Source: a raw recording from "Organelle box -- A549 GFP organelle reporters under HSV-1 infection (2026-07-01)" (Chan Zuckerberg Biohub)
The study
Live A549 human lung adenocarcinoma cells, each well carrying one GFP-tagged organelle marker, were left uninfected or given mCherry-tagged herpes simplex virus 1 (HSV-1) at MOI 3 and imaged on a spinning-disk confocal every 3 h.

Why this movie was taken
It is one of 16 fields from infected well B5 with the G3BP1 marker; 9 fields of uninfected well A5 are the control. The collection pairs organelle reporters with infection; this field was not chosen for what it shows. Four panels show the same field: top left, GFP-tagged G3BP1 (a marker for stress granules), maximum projection that may not span the full cell depth; top right, label-free phase, one plane; bottom left, the virus's mCherry, which fills infected cells, one plane; bottom right, Hoechst (DNA), one plane. Seven frames: 0, 3, 6, 9, 12, 15 and 18 h after virus was added. 0.351 µm per pixel. Fluorescence is reduced in size, at fixed contrast with gamma 0.7; the brightest parts can saturate. Bleaching, drift and focus are uncorrected. Cells can move, divide or detach unseen between frames, and fields of one well may overlap.

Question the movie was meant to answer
Do G3BP1 distribution and brightness, cell shape, viral mCherry and DNA staining change over 18 h after virus is added, and if so when and in which cells?

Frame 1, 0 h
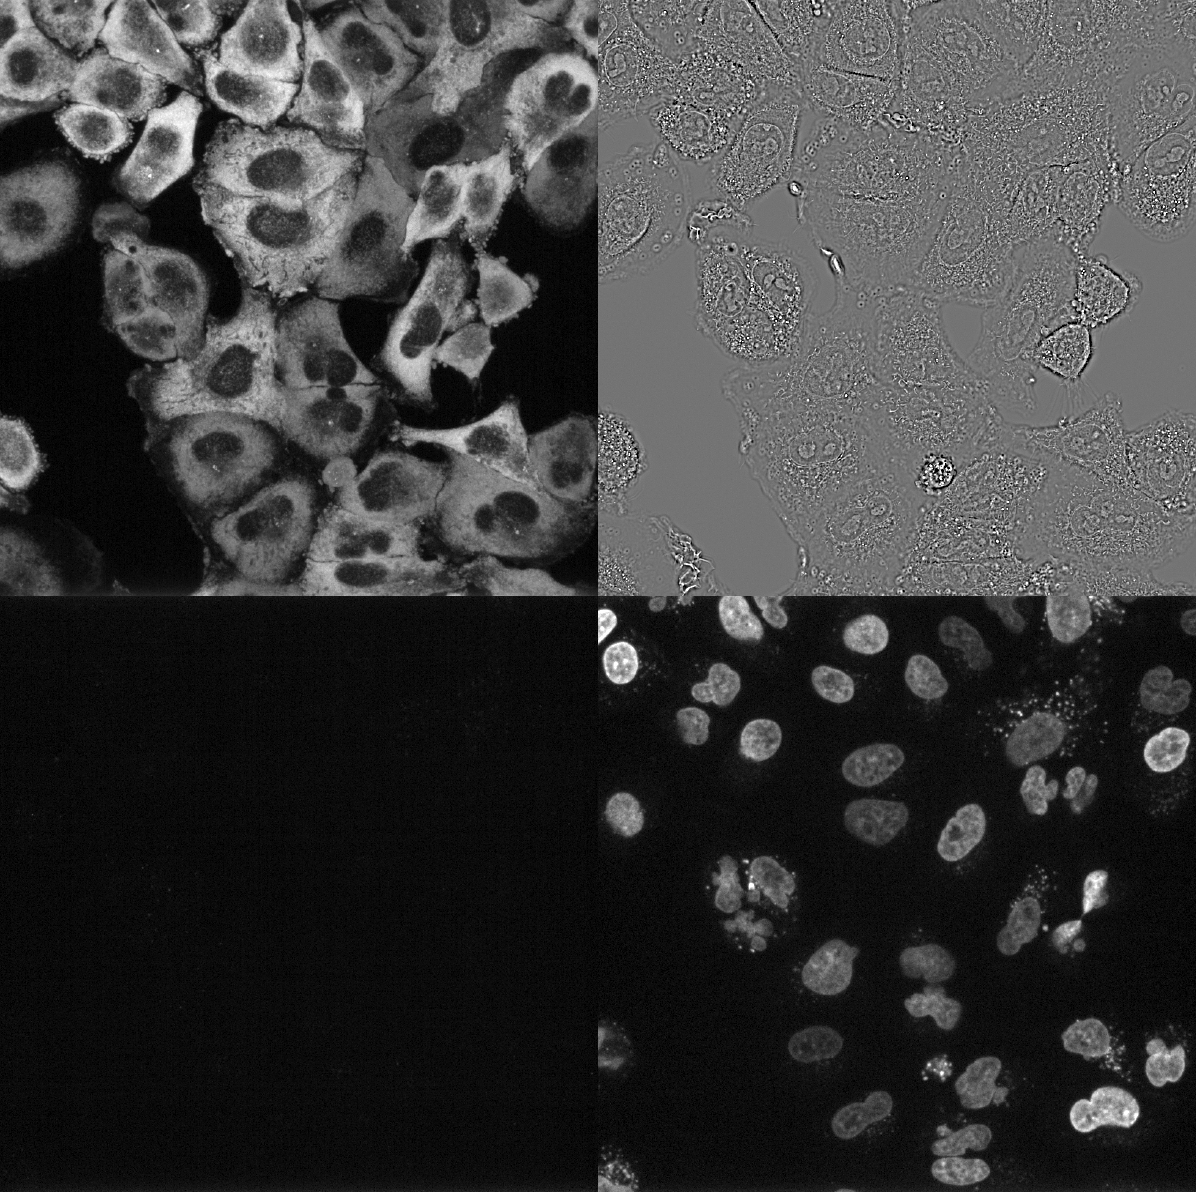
These A549 lung epithelial cells use G3BP1 as an RNA-binding switch. In unstressed cells it stays dispersed in the cytoplasm. In other work, when kinases such as PKR sense viral double-stranded RNA and phosphorylate eIF2α, translation stalls and G3BP1 condenses with the released mRNA into stress granules. HSV-1 is known to resist this: ICP34.5 reverses eIF2α phosphorylation, Us11 restrains PKR, and vhs degrades mRNA (PMC6821131). The experiment asks whether granules form, stay suppressed or appear only in some cells as infection proceeds.

At virus addition, the cells are at their pre-expression baseline. No cell shows viral mCherry above background, as expected before viral genes are expressed. G3BP1 fills the cytoplasm and is largely excluded from nuclei, with only a few small bright puncta in scattered cells, so there is no widespread granule response. Its level differs between cells, probably reflecting uneven reporter expression. Most cells are flat and attached, in patches with open gaps.

The population already carries some damage. Several nuclei are lobed, a tight cluster of three cells outlined by G3BP1 has irregular nuclei, and two compact neighbours remain joined by a DNA bridge, probably from faulty chromosome segregation. One small rounded body with punctate Hoechst is probably a dying cell. These defects precede any viral effect, and lobed nuclei also occur in the uninfected well.

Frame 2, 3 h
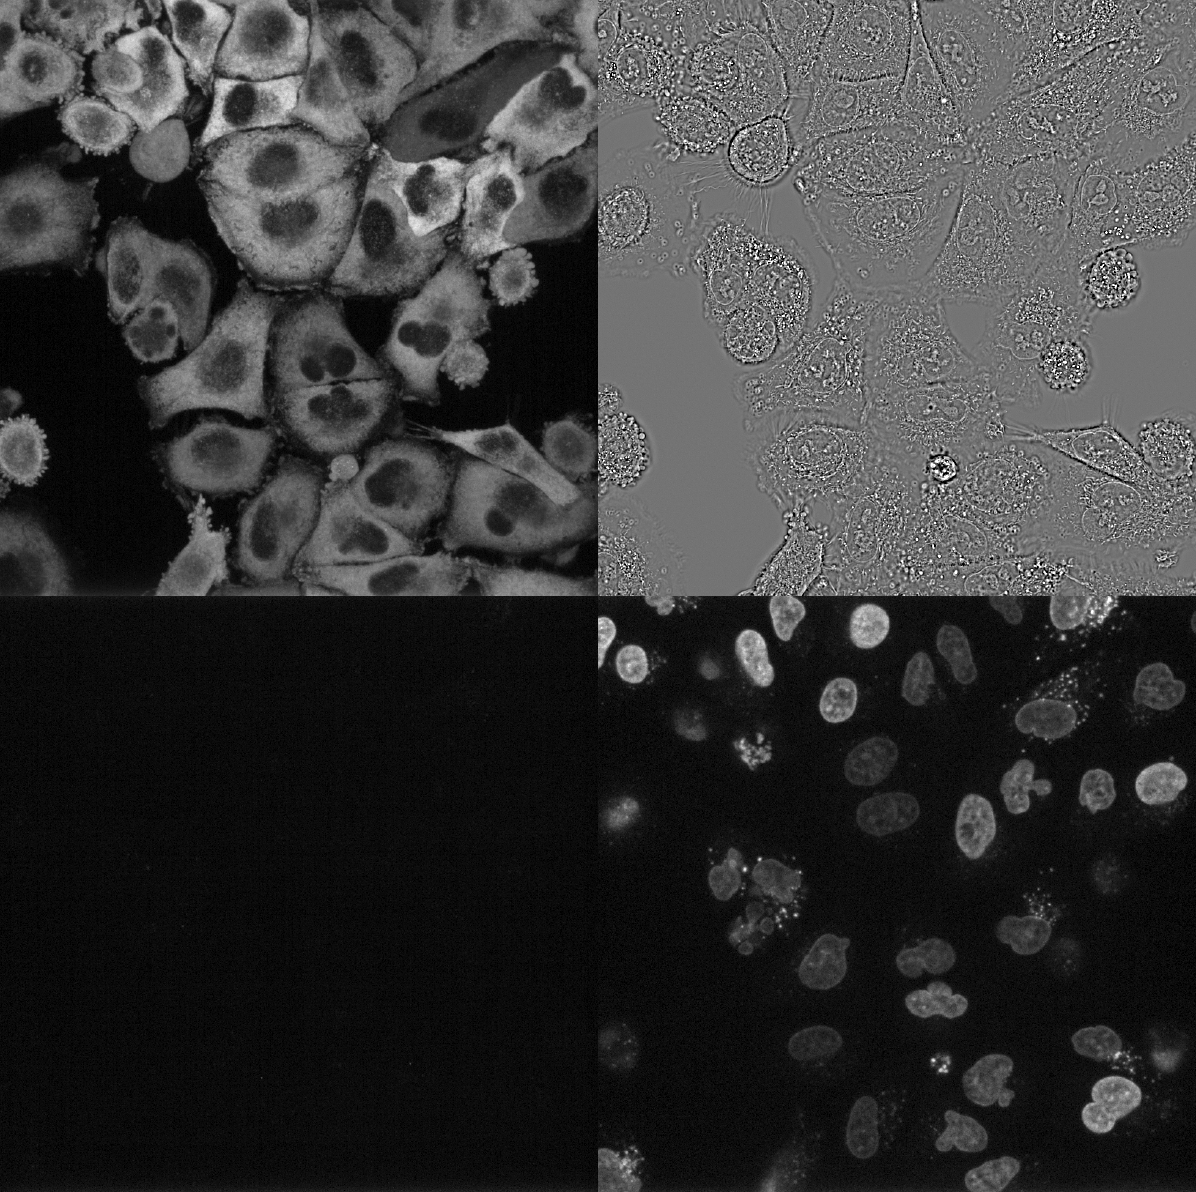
The cells are still in an early, pre-reporter stage, with no diffuse mCherry above background. This doesn't show that they are uninfected: in other work, HSV-1 entry and immediate-early expression occur within these hours, and fluorescent protein also needs time to accumulate and mature. G3BP1 remains dispersed in the cytoplasm, without a granule response. It is smoother and about 14% dimmer, against 4–8% in uninfected fields, so bleaching probably accounts for only part of the loss.

Adhesion changes locally. Several cells have withdrawn their thin margins, opening gaps between neighbours, but the population still covers about two thirds of the field. Uninfected cells spread to cover about 15% more area over the same interval, so the infected layer has stopped spreading rather than collapsed. The bridge-linked pair has rounded up, blebbed and moved apart; no bridge is now visible, though their nuclei lie out of focus. Early infection could contribute, but so could ordinary motility or pre-existing damage.

One smooth, rounded cell anchored by retraction fibres has clumped DNA and G3BP1 throughout, probably mitosis after nuclear envelope breakdown, although death is possible.

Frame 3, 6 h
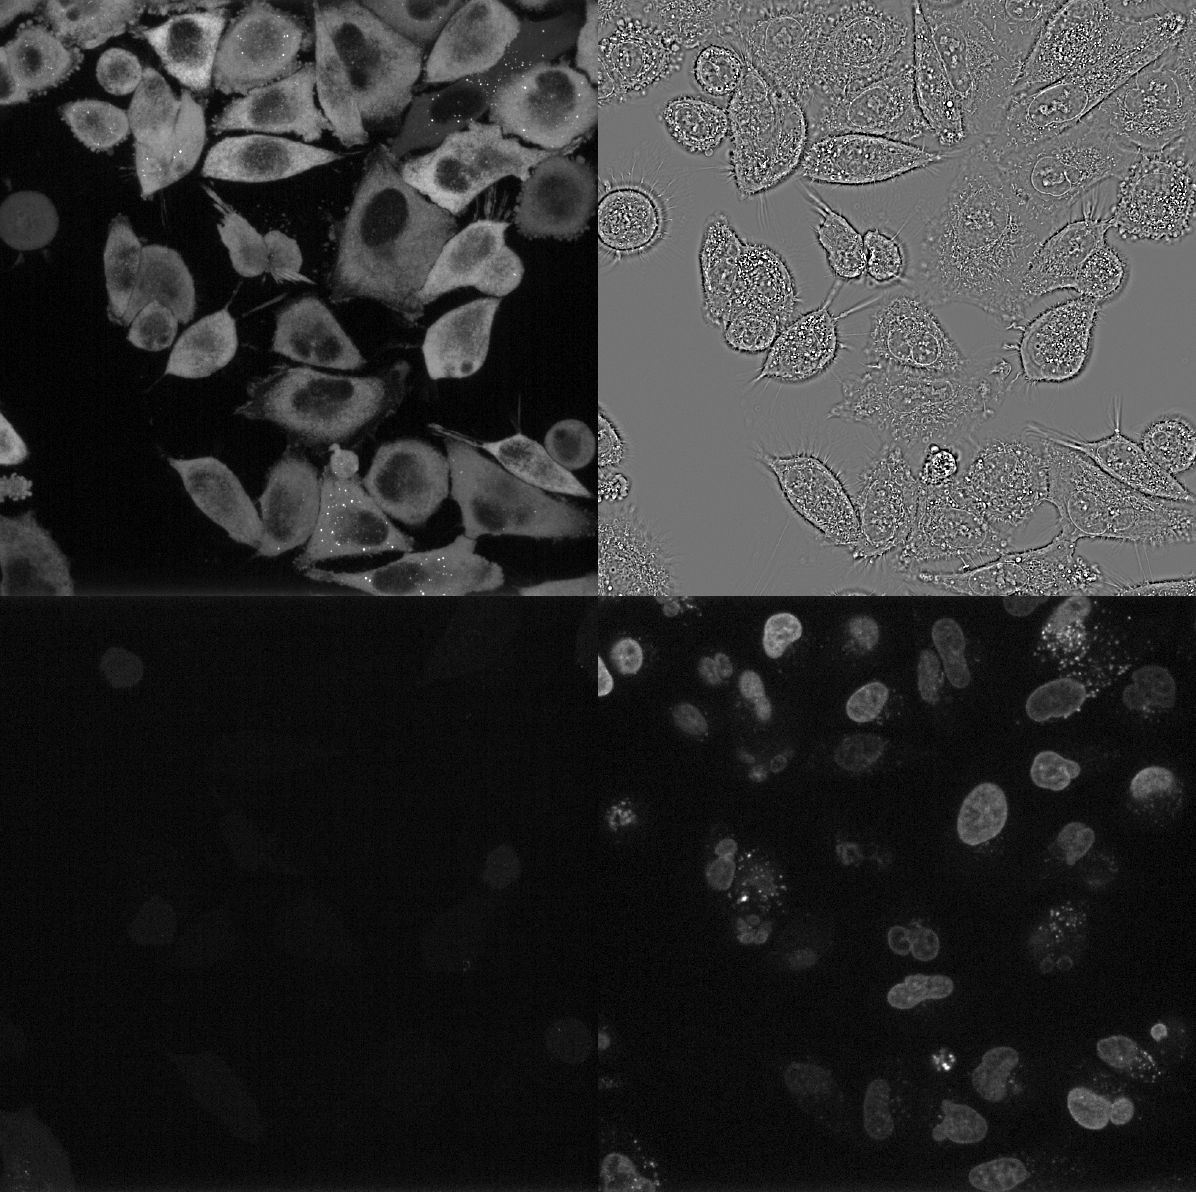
Infection now becomes detectable: faint mCherry appears in a minority of cells, including several compact, rounded ones, showing that viral reporter expression has begun unevenly. In these cells G3BP1 stays mostly diffuse. Discrete G3BP1 granules have instead formed in about six other cells, all with mCherry at background. The clearest are two flat neighbours near the lower edge that lacked granules at 3 h, one now holding about 20, and a large G3BP1-poor cell. These are probably stress granules; they don't coincide with the cytoplasmic Hoechst puncta. The pattern fits viral suppression of granule assembly in reporter-expressing cells, but the granular cells could be bystanders or infected cells at an earlier stage, and mCherry lag prevents a distinction.

Retraction has accelerated: covered area falls from about 68% to 52% of the field, while uninfected cells keep spreading. Cells that shared broad borders have become spindle-shaped or rounded, leaving retraction fibres and wider gaps, so infection-driven cytoskeletal and adhesion changes are likely.

The earlier rounded cell may have divided, as two adjoining bodies now occupy its vicinity. A previously flat cell at the left edge has rounded with clumped DNA and G3BP1 throughout, again suggesting mitosis, or death.

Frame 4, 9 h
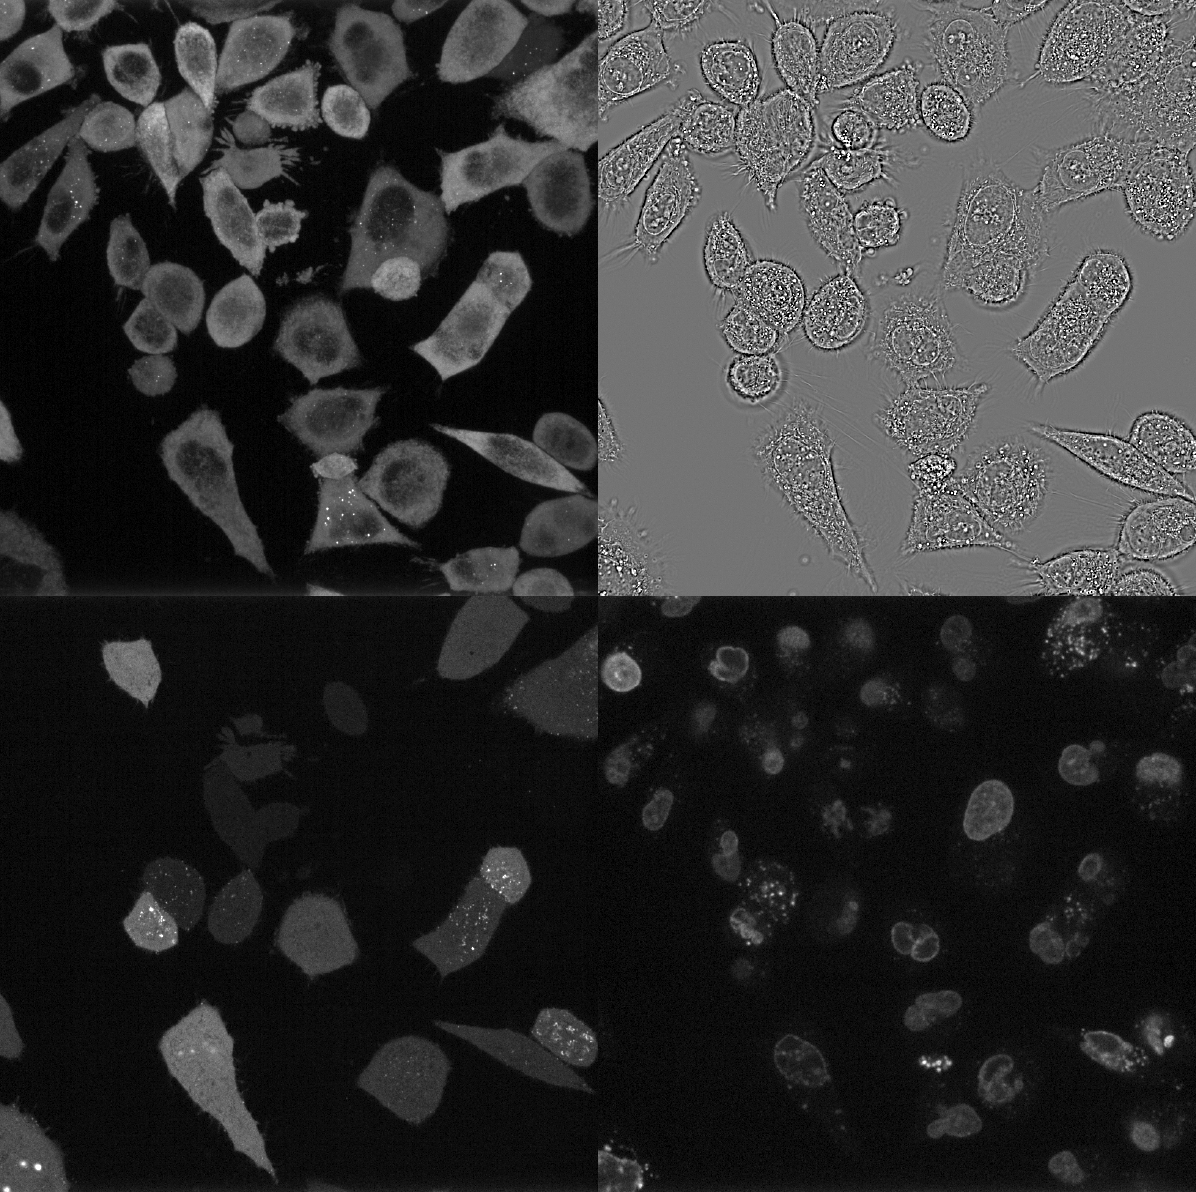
Viral gene expression has become strong and widespread: nearly half of the cells now contain mCherry, and several that were faint at 6 h are much brighter. The range of levels suggests that infection is advancing asynchronously. In many reporter-positive cells, Hoechst forms a rim around a dim nuclear interior, whereas the large reporter-negative nucleus keeps evenly textured chromatin. This pattern fits HSV-1 replication compartments pushing host chromatin outward (seen directly in PMC6832731), though the compartments aren't labelled here.

G3BP1 still separates along the same line. Reporter-bright cells keep it mostly diffuse, while the flat mCherry-negative cell near the lower edge has kept most of its granules for 3 h and several other negative cells now have them, including two spindle cells at the left edge. This strengthens the case for viral suppression, but isn't absolute: one bright cell has a few G3BP1 puncta. Some positive cells also contain mCherry puncta, perhaps protein in lysosomes.

Those two spindle cells lie where a rounded cell with clumped DNA stood at 6 h. Both have single, G3BP1-excluding nuclei, so they are probably its daughters and that rounding was mitosis.

Retraction continues, and one faintly positive cell is blebbing. The small body with clumped DNA still looks like a dying cell.

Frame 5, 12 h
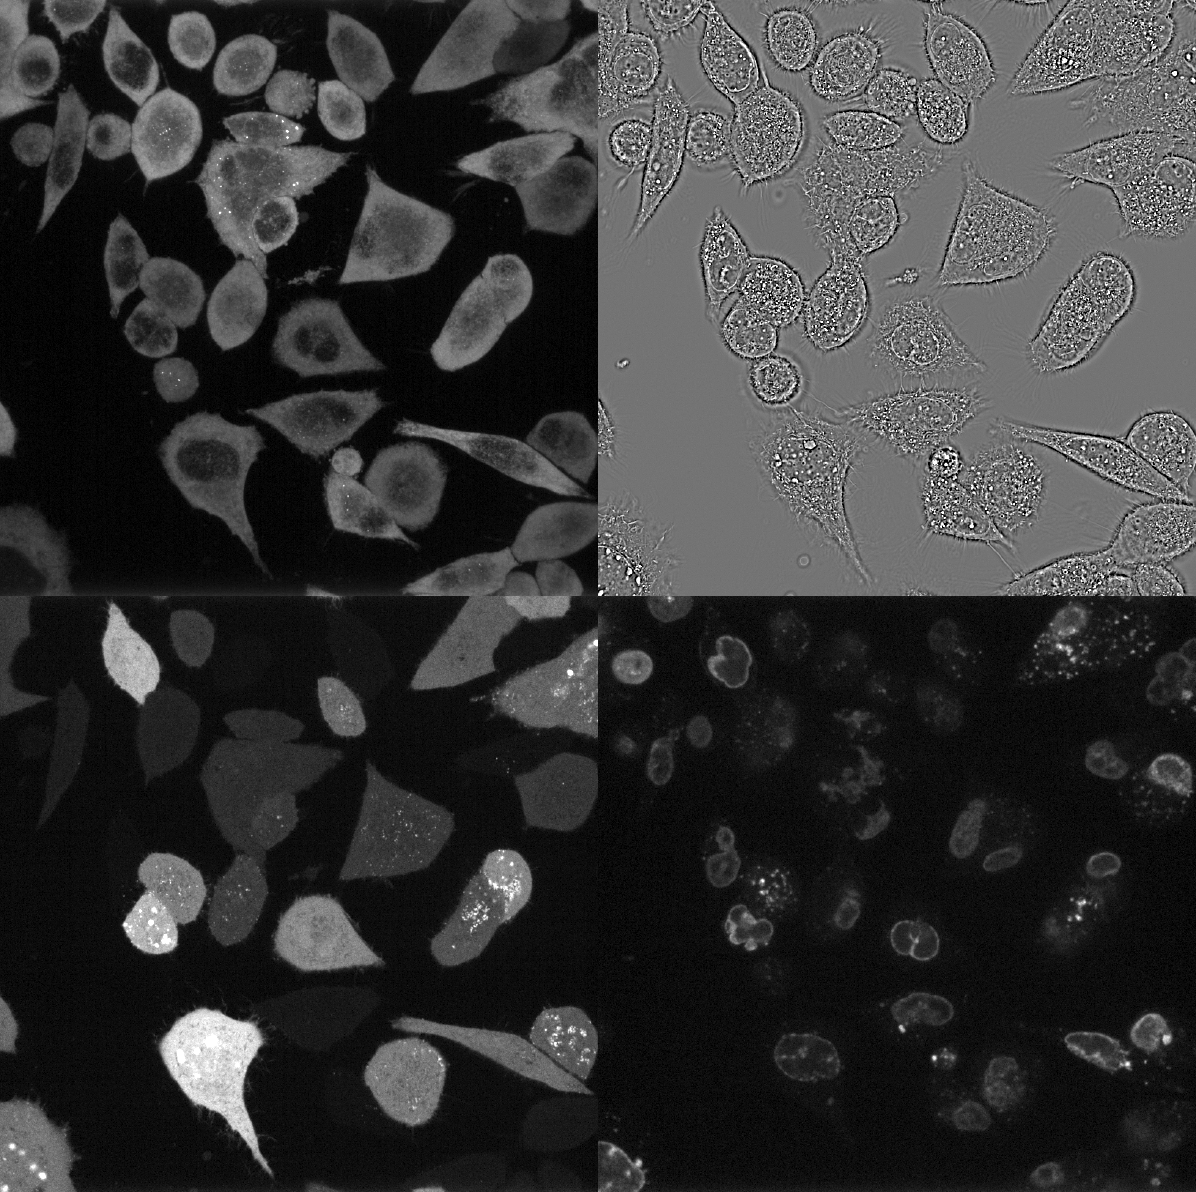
Viral expression now spreads through most of the population: early reporter-positive cells brighten, one nearly to saturation, and many previously negative cells become faintly positive. This fits staggered infection, though secondary spread is possible. More nuclei show a thin Hoechst rim around a dim interior, consistent with expanding replication compartments. In one abutting pair, mCherry puncta intermingle with cytoplasmic Hoechst puncta without coinciding, so they are probably different compartments; the pair's different diffuse mCherry levels argue against a shared cytoplasm.

Granules fade as the reporter appears. The lower flat cell drops from about 15 granules to 4 while shrinking and gaining faint mCherry; the upper granular cell and the left-edge spindle cell lose theirs and also turn positive. Viral disassembly or stress recovery could explain this. Yet a broad body and the small cell capping it, both dimly positive, now contain puncta, so mCherry doesn't strictly exclude granules.

Retracted, dimly positive cells in that area give way to this broad flat body with irregular DNA. Its continuous mCherry suggests possible fusion, but respreading or overlap remains plausible. Near the left edge, a G3BP1-bright spindle and the paler cell beside it are likewise replaced by one large rounded cell without a visible border, which raises the same possibility.

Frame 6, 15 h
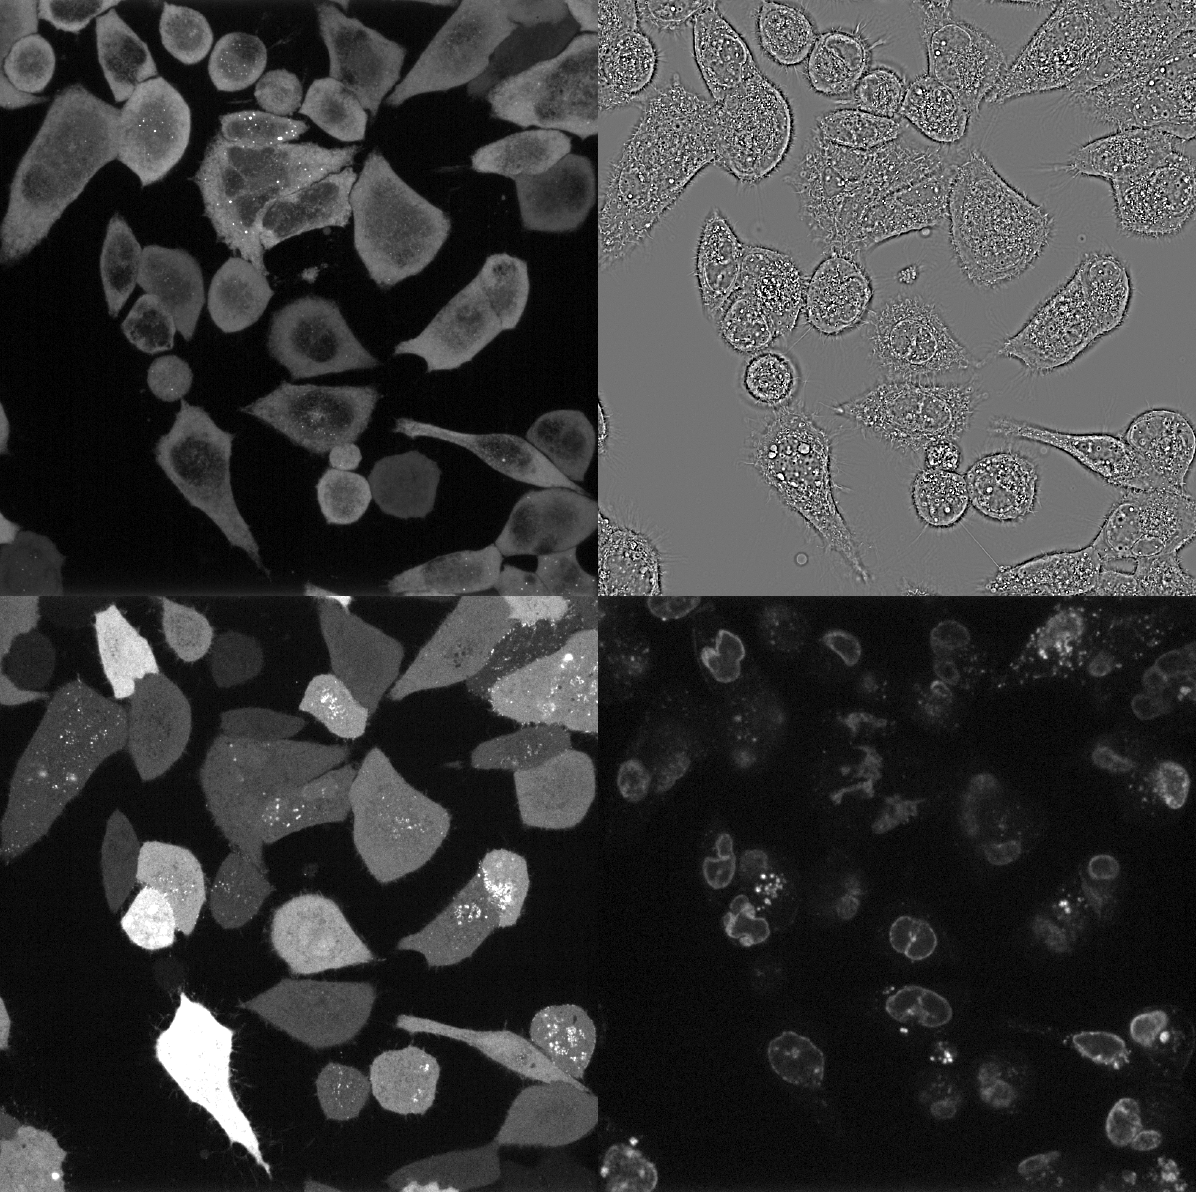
Late viral gene expression now dominates: nearly every cell contains mCherry, and the brightest saturates as its body narrows. The lower flat cell, barely positive at 12 h, is now clearly positive; it has rounded into a ball and no granules remain visible. A small rounded cell remains almost negative, so expression is still uneven.

Viral expression doesn't prevent all granules. The flat cell just above that ball also turns clearly positive, yet gains a small group of G3BP1 puncta at its nucleus. The broad flat body and the small cell capping it keep puncta while becoming brighter in mCherry, so suppression is incomplete or these puncta resist disassembly. In contrast, one rounded positive cell loses about a quarter of its diffuse G3BP1 while its mCherry rises slightly, which argues against gross leakage; host shutoff is possible, though focus may contribute.

The flat body still holds irregular DNA, but the formerly rounded cell on it has spread and keeps a distinct mCherry level, so these two probably haven't fused. At the left edge, a spindle cell and its two small rounded neighbours, which had different mCherry levels, are replaced by one broad body with even mCherry and no internal G3BP1 border. Fusion fits this better than the respreading of one cell, though the merging itself fell between frames.

